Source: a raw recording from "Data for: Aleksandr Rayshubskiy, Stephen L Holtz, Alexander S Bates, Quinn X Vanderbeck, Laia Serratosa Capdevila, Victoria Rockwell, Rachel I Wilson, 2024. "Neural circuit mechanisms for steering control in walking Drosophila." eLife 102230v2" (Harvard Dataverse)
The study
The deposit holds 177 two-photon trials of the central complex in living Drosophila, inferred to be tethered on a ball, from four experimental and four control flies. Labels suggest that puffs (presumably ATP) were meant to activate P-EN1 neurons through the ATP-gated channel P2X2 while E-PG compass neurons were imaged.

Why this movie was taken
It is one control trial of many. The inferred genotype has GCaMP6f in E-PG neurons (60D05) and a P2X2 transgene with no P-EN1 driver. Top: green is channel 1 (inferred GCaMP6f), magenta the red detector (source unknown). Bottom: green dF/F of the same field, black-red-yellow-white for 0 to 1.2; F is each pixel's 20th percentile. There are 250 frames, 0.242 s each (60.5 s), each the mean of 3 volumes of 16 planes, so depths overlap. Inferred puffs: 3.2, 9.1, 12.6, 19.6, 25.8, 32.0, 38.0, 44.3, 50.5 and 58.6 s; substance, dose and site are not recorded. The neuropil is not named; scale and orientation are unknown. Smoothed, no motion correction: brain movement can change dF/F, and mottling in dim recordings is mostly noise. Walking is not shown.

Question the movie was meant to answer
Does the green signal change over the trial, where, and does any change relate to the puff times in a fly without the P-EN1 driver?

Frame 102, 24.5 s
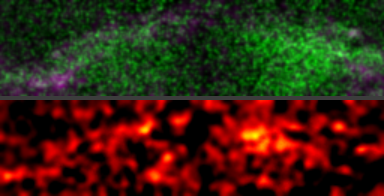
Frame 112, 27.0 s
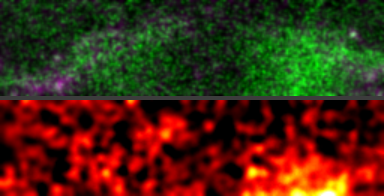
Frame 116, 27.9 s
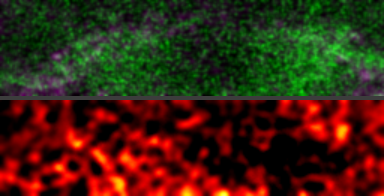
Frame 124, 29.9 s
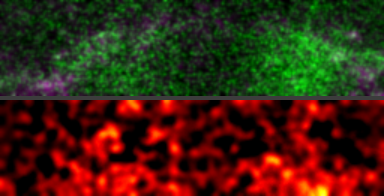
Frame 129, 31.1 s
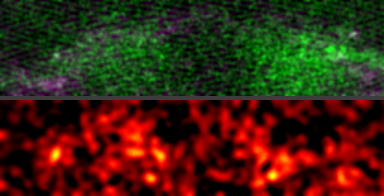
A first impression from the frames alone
E-PG activity leaves one group of processes as the neighbouring group lights up. The frames show a strong band along the lower edge of the brighter patch at 27.0-27.5 s. By 27.9 s it has gone, while foci appear beneath the dim stretch and in the dimmer patch. At 29.2 s the dimmer patch is still active and the brighter core is almost black. This is the only clear exchange between patches in the trial, and it begins over 1.5 s after the last inferred puff. A compass bump carried along the array, with broad inhibition of the E-PGs left behind, is the best-fitting inference. It happens without P-EN1 being driven by the P2X2 route. The excursion is brief and the brighter patch is active again by 29.9 s, as expected if the fly turned out and back.

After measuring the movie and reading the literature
Fly compass activity sweeps sideways and comes back
Once in a one-minute recording, a patch of activity in a fly's compass neurons slid from one side of the view towards the other over about two seconds without its usual driver being stimulated, as this compass is already known to do.

Ball rotation, single planes and the unseen part of the ring are not available, so whether the fly turned, and why the activity moved, is untested. What is seen is one event, with one mirror image, in one movie.

The fly's E-PG neurons form a compass: a patch of activity on the ring-shaped ellipsoid body moves round as the fly turns (PMC5440168). At 27-29 s the right region fell from +0.54 to -0.06 dF/F while the middle rose from 0.17 to 0.38 and the left from 0.12 to 0.21. Peaks run from the right at frame 113 through x240 at 114 and x208 at 117 to x144-176 at 118. The two halves of the field oppose each other over the trial (r=-0.49, p=0.005), with no such opposition in red (+0.10). It is not the only exchange: a mirror handoff occurs at 13.8-15.0 s.

Some measurements go the other way. Red in the middle region rose by 0.105 across the event, so dividing by red would remove more than half of the middle's gain, though not the fall on the right. Positional order within this movie is 5 of 5 comparisons but p=0.074. An event count used at first is at or below its null in all six movies and is not used. Total lower-field green fell rather than being conserved.

Among the five other movies, two pass both tests: control fly 04 trial 5 and control fly 02 trial 16. The latter has no logged puff, and one patch runs along the arc and back. Controls fly 04 trial 12 and fly 01 trial 18 fail, and experimental fly 22 shows opposition without clear order. So 2 of 4 other control movies support a travelling bump. Puff-triggered averages show no consistent effect over 9 puffs, but one indirect response cannot be excluded.

Two parts of the interpretation are not shown. 'Broad inhibition': the right patch sinks only to a floor it reaches at other times. 'Turned out and back': the right re-lights while the left is still raised, with no visible sweep. Depth averaging and cropping could hide the return path; with brain tilt, averaging could also change relative brightness, which is the main surviving rival.

The source paper (PMC12279373) reports that in controls lacking PEN1 Gal4 bump jumps are occasional and likely coincidental because the bump often moves spontaneously, and that 35% of them return. The most likely account, at about 0.85, is that this event is an example of that known behaviour, and nothing conceptual is left as new.

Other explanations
1. Brain tilt or focus change, about 0.08. For: red rises in mid by 0.105; fly01 t18 shows that red can oppose across halves (-0.42). Against: in-plane shift 0.5 px or less; red in right (-0.03) does not follow the green fall from +0.54 to -0.06; red across halves +0.10. Green bleed-through could also explain the red rise; untested.
2. Puff-evoked jump, about 0.05. For: handoff 1.5-1.8 s after the 25.8 s puff. Against: puff-triggered means not different from chance (right -0.07, p=0.43; mid 0.04, p=0.17; left 0.004, p=0.78; 9 puffs). Events within 2 s of a puff: 1 of 2 in this movie (chance 0.32), 1 of 5 in fly04 t05 (0.30), 2 of 5 in fly01 t18 (0.20). These counts are too small to exclude one indirect response.
3. Noise, display scaling or unrelated changes in two patches, about 0.02. Against: present in green averages over about 8 frames, p=0.018 and p=0.005.

Projection and averaging: each frame averages 16 planes and 3 volumes and crops the ring. That can blur depths and hide the path of the bump, and with tilt could change relative brightness, but averaging a static scene would not give an ordered right-to-left passage (inference).

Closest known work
Nearest: PMC12279373 (opened). Same experiment and control genotype; it reports spontaneous bump movement and occasional returns in controls. It differs only in giving summaries; nothing conceptual is left as new.
PMC5440168, Angular velocity integration in a fly heading circuit (opened, passages): E-PG dendritic calcium forms one bump that moves round the ellipsoid body as the fly turns, including in darkness. It has walking data, which this movie lacks.
PMC5306390 and PMC7419142 (found by search, not opened): ring attractor models of the circuit.

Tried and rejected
Image shift, red traces, duplicate frames and saturation: none explains the fall in the right region; the red rise in mid is unresolved. Puff-triggered averages: no effect found. The exchange-event detector was dropped as evidence: its counts are at or below an independent-shift null in all six movies. That null breaks the correlation of neighbouring bins, so it makes more opposed pairs and is hard to beat, but the counts cannot be used as proof. It was replaced by opposition of halves and interior order, which do find the visible travelling patches in fly02 t16. Order measured with the selected end bins included was dropped because the selection favours it. Whole lower-field green fell from 0.238 to 0.205 across the event, to the trial median of 0.204, so the activity gained in mid and left does not replace all that is lost on the right. Seelig and Jayaraman (2015) and Green et al. were not found by search and are known only as cited.

